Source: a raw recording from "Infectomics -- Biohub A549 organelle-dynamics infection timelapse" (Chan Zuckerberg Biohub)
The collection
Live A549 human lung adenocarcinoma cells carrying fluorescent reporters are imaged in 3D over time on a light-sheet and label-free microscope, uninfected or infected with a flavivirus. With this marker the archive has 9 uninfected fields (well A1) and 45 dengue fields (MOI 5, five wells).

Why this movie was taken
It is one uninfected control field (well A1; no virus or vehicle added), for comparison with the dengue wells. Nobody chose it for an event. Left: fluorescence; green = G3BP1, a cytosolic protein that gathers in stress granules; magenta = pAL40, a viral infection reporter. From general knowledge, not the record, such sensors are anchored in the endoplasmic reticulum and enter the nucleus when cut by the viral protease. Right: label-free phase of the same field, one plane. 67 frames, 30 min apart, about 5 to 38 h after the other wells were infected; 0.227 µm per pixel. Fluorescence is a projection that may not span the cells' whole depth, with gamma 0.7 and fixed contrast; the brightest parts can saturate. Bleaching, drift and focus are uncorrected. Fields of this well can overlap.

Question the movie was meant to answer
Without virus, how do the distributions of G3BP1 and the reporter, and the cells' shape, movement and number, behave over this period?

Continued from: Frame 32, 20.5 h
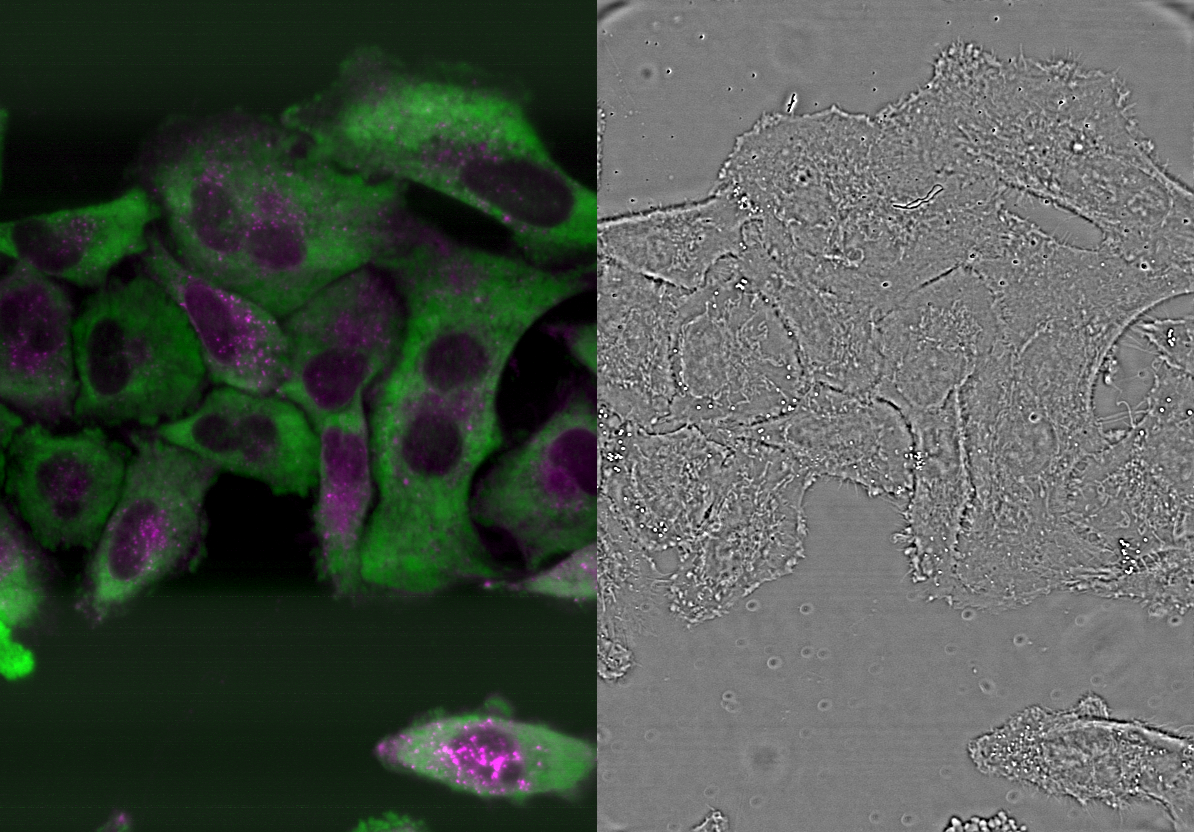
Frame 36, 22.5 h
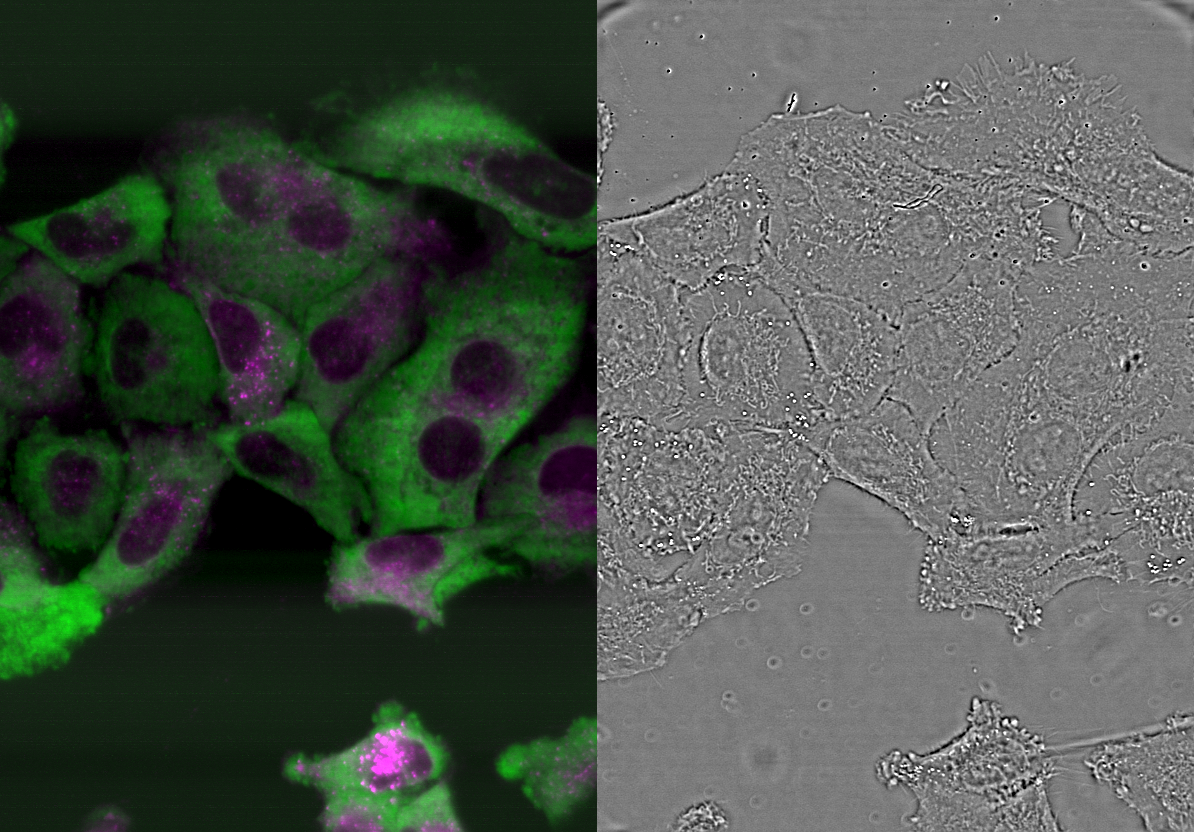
The solitary cell below the island has divided, so cells proliferate outside it too. It narrows to a spindle shape at 21.0 h and is round at 21.5 h, with a central bar that is probably the metaphase or early-anaphase plate. Its pAL40 puncta flank that bar, and by 22.0 h both daughters hold some, which fits organelles cleared from the chromosomes and shared between them. By 22.5 h the daughters are respreading, still linked by thin strands.

The hazed daughter squeezes out as a blebby wedge at 21.0 h, then turns and flattens along the binucleate cell's lower edge. Its nucleus looks lobed at 21.5 h and smoother later, probably from mechanical deformation. The reporter is now at least as strong around the nucleus as over it, favouring leakage or overlap above true nuclear accumulation.

As the binucleate cell closes the gap on its right, vacuoles appear there and largely collapse by 21.5 h, consistent with fluid uptake at an active margin. The blebby left-edge body spreads into a broad lamella, so it was an entering cell. G3BP1 shows no clear granules, though that lamella is nearly saturated.

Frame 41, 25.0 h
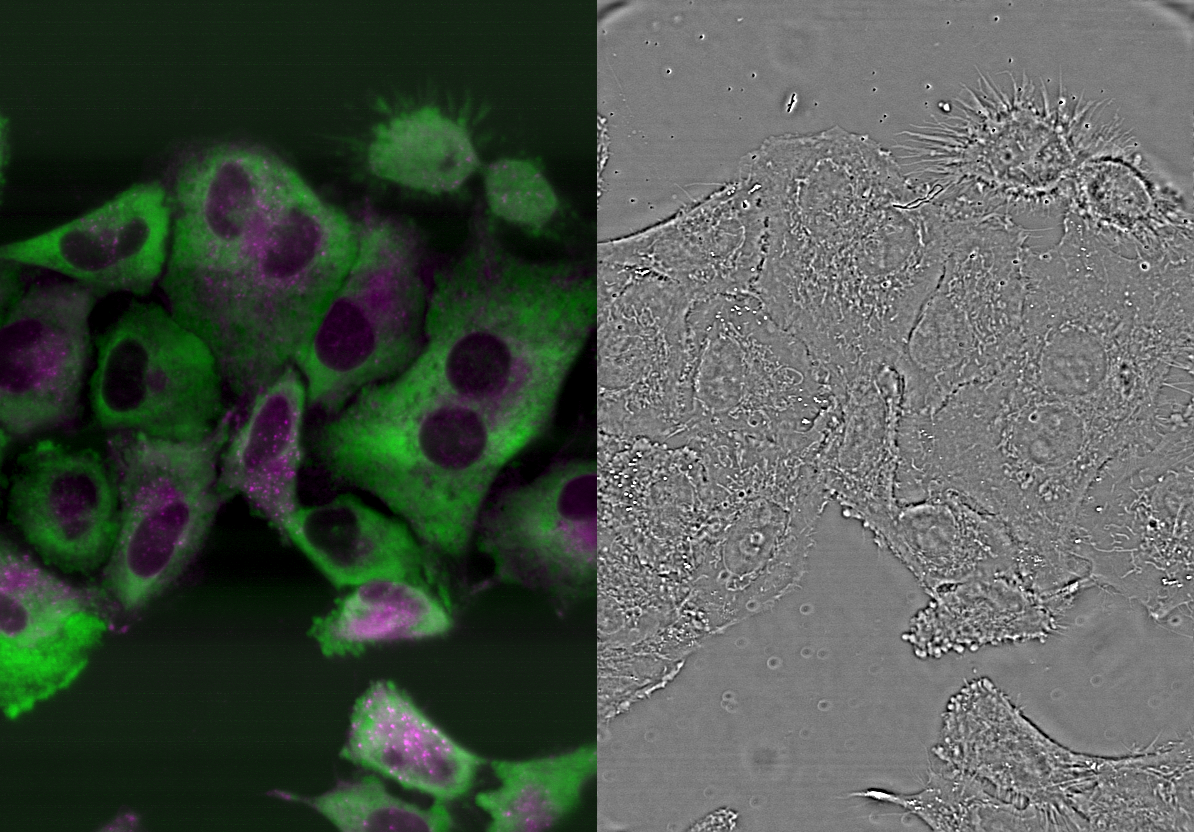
Another division, in the fan-shaped cell at the upper right margin, keeps this uninfected island growing. The cell is still flat with an intact nucleus at 24.0 h. By 24.5 h it has contracted to a smooth lens, and G3BP1 fills the former nuclear region except for an irregular dark patch, probably condensed chromosomes. Two bodies lie side by side by 25.0 h, ringed by retraction fibres that will probably guide respreading.

Inside the island, the puncta-rich cell squeezes down past its neighbours, its nucleus narrowing, to near the free margin. The binucleate cell withdraws its lower extension and broadens leftward; its vacuole of 23.5 h is gone by 24.0 h, in keeping with fast macropinosome turnover. In the last half hour most of the field also shifts together by about 4 µm, so only movement relative to neighbours counts as migration.

The solitary cell's daughters have respread and separated, confirming that division, and a third cell has climbed in from below between them. By 23.5 h one daughter carries a dense pAL40 cluster and the other more scattered puncta, so inheritance or clustering may be uneven. The hazed daughter becomes compact, its reporter strongest beside the nucleus, again favouring non-nuclear signal. G3BP1 forms no clear granules.

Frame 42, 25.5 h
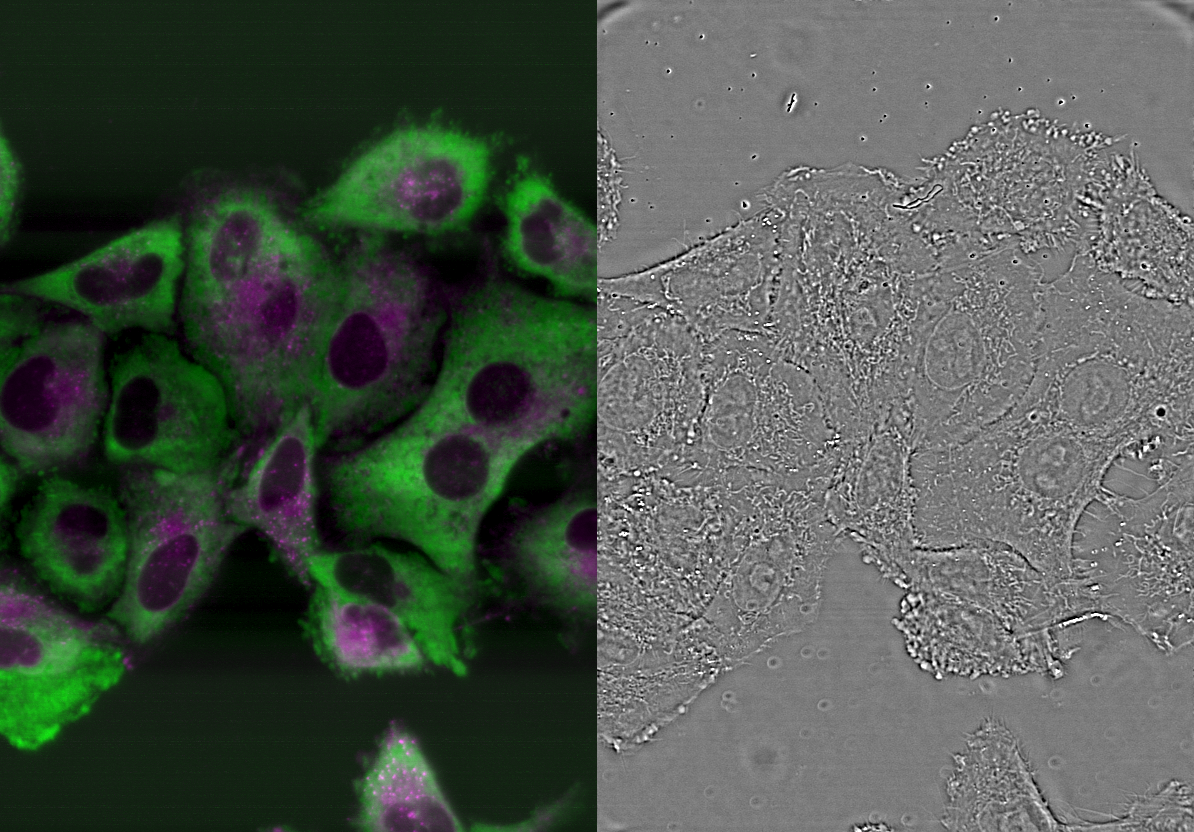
The new daughters at the upper right margin have re-entered an interphase state within half an hour, confirming that division. Both have flattened and drawn apart, with ruffled edges replacing much of the fringe of retraction fibres, as adhesions re-form and cortical tension probably falls. G3BP1 is again excluded from their nuclei, so the envelopes have resealed. The left daughter has a pAL40 patch over or against its nucleus, which projection cannot place inside it.

The binucleate cell's right flank pulls inward into a smooth concave edge, opening a gap to its neighbour. Strands still span the gap, probably retraction fibres at lingering adhesions. The hazed daughter tucks against the cell above, and its reporter now lies mostly to one side of a darker nucleus, again favouring perinuclear signal. In the puncta-rich cell, the compartments crowd below the nucleus, toward the free margin.

Most cells, including separate ones below the island, also move about 7 µm in the same direction in this half hour. That is more likely a shift of the sample or stage than coordinated migration, so the apparent descent of the left-edge lamella and of the cells below is not evidence of active movement. G3BP1 remains free of clear granules.

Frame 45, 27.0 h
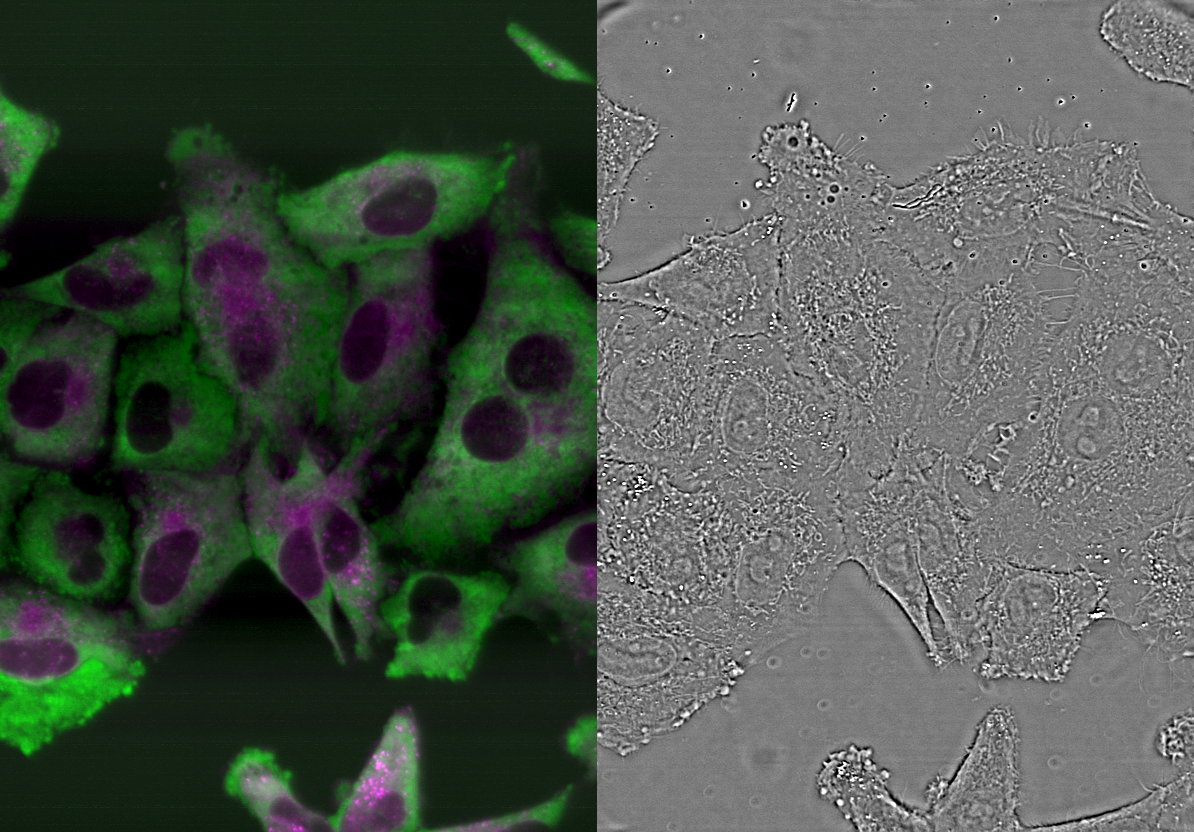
The lower margin is swapping neighbours quickly as the binucleate cell shifts its bulk upward and to the right. Its concave right flank closes by 26.5 h, so the earlier retraction there was temporary. The hazed daughter flattens beside its more G3BP1-rich neighbour at 26.0 h, then parts from it. The puncta-rich cell meanwhile slides down, and by 27.0 h the pair lie side by side as spindles with pointed tails at the free edge, probably held by adhesions. Their reporter stays mainly beside the nuclei.

The upper cell with two nuclear profiles pushes a blebby, vacuole-bearing protrusion onto open substrate between 26.5 and 27.0 h, so vacuoles at an active margin are not unique to the binucleate cell; macropinocytosis is again likely.

The left of the two new upper daughters elongates, and the reporter patch over its nucleus largely fades, favouring mobile compartments outside the nucleus over stable nuclear signal. Its sister moves away to the right. Other cells enter the field edges, some blebbing. G3BP1 stays diffuse, and no division is visible.

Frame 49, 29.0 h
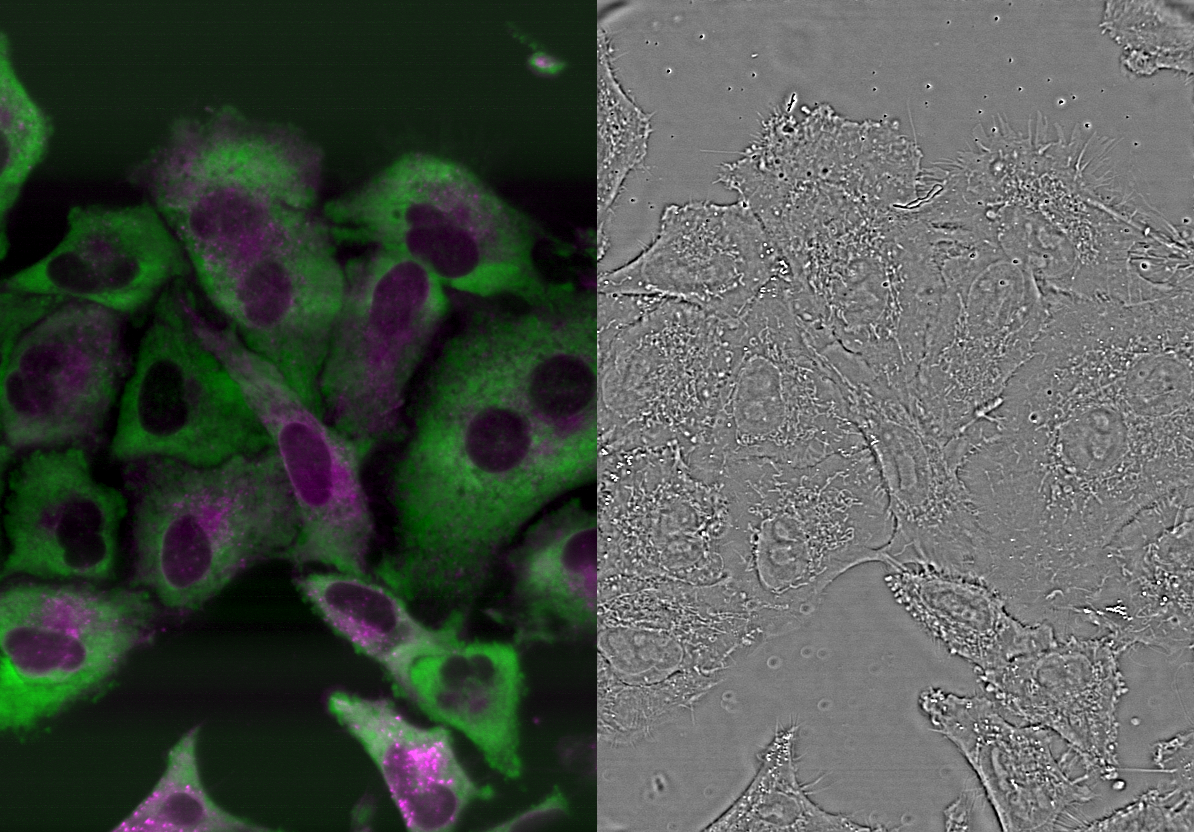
Two cells that shared the free edge at 27.0 h have taken opposite courses. The left one retracts its tail by 27.5 h, broadens inward, then elongates between its upper neighbours, reaching deep into the island by 29.0 h. It probably lost its hold on the open side and gained traction within the sheet. Its puncta-rich partner stays outside, shortens, and by 29.0 h touches the G3BP1-rich cell with the lobed nucleus as that cell drifts outward. The lobes are reshaped without division, suggesting a deformable nucleus.

The inserting cell's reporter evenly fills the nuclear outline, so my earlier preference for purely perinuclear signal was too strong; some may be inside, without virus.

Below, two blebby cells at 27.5 h elongate by 28.0 h without dividing, so their blebbing reflects motility. The upper cell with two nuclear profiles repeatedly extends and withdraws a lobe before spreading a broad, ruffled lamella at 29.0 h, with its vacuoles largely gone. G3BP1 forms no clear granules.

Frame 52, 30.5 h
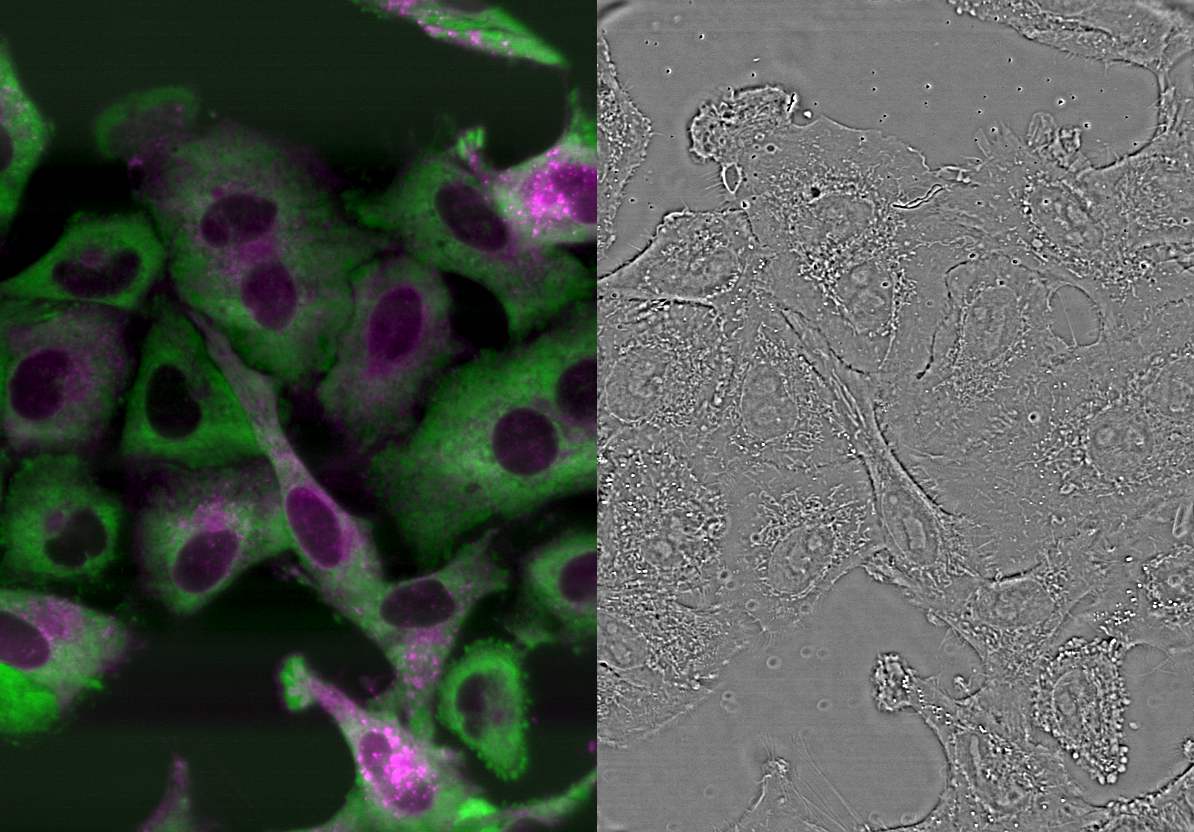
The inner cell is losing its place in the island. Its nucleus slides back toward the free margin while its rear thins into a long process still lodged between its upper neighbours, probably held there by adhesions as traction or elastic recoil pulls the body outward. Reporter still fills its nuclear outline, so the virus-free background persists. Its puncta-rich partner wedges below the binucleate cell, while the lobed-nucleus cell detaches and becomes compact and blebby. G3BP1 remains excluded from that nucleus, so this contraction is not yet mitosis.

At the upper right, a puncta-rich cell reaches the upper-margin daughter with a thin process at 29.5 h and is alongside it by 30.0 h. That daughter shifts toward it, and a smooth-edged gap opens behind, probably as cell contacts give way under tension.

The upper cell with two nuclear profiles gains a large vacuole by 29.5 h that shrinks by 30.0 h, again fitting macropinosome turnover. Below, one of the two cells that had blebbed at 27.5 h withdraws, leaving retraction fibres, while the other extends a ruffling front toward the island. G3BP1 forms no clear granules, and no division is visible.

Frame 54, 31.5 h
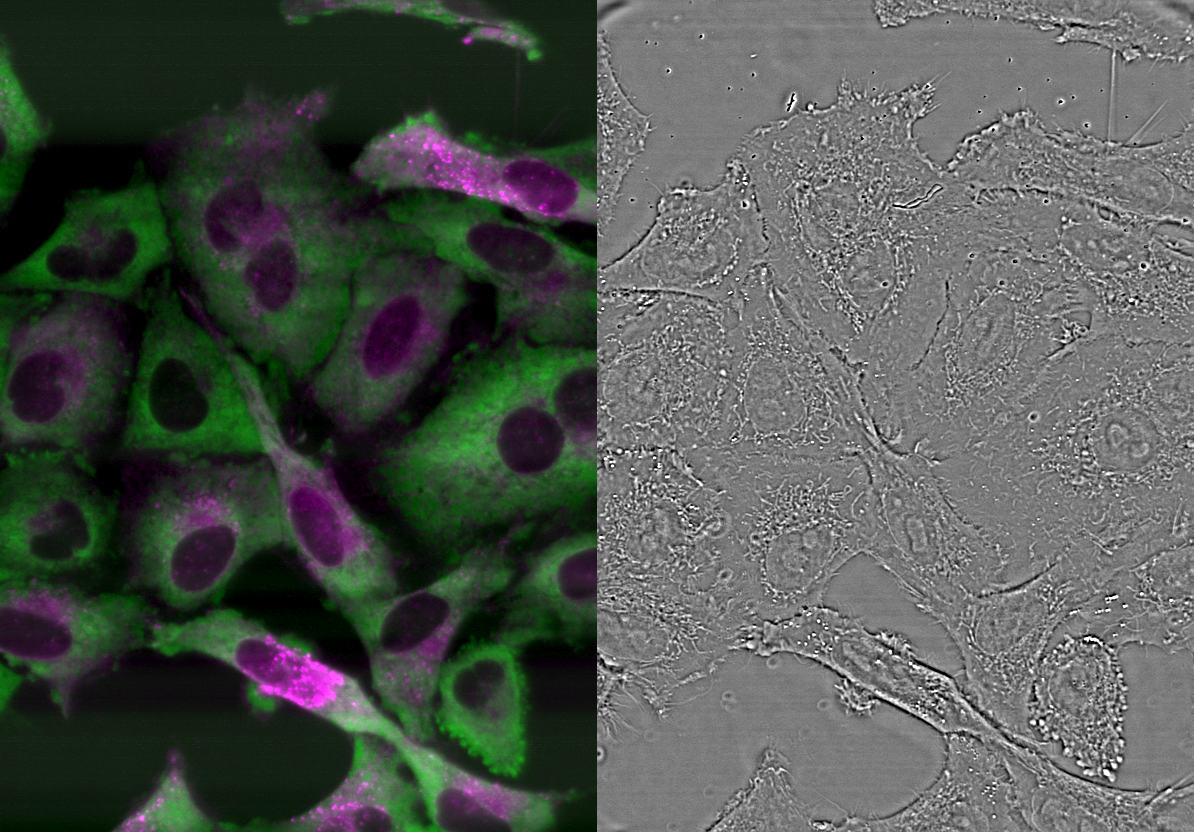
The open space below the island is being bridged by a migrating, puncta-rich cell. Its G3BP1-filled front ruffles toward a reporter-bearing cell at the left margin, and by 31.5 h their edges meet or nearly meet while its tail stays thin behind. The nucleus now leads and most pAL40 compartments trail it, consistent with cytoskeletal rearrangement during polarised migration. The left-margin cell spreads toward the newcomer. A sharp step in G3BP1 level shows that the bright lamella below it probably belongs to a separate cell, which meanwhile draws in and leaves retraction fibres.

At the upper right, the other puncta-rich cell pulls away from the cell at the top, stretching their broad connection into thin tethers, and elongates along the upper-margin daughter. The gap behind that daughter largely closes by 31.5 h, so that contact loss was temporary. The upper cell with two nuclear profiles moves its protrusion along its free edge, then spreads it rightward.

The inner cell stays anchored by its process and keeps its nuclear reporter. The detached cell remains blebby with G3BP1 excluded from its nucleus, still arguing against mitosis. G3BP1 forms no clear granules.

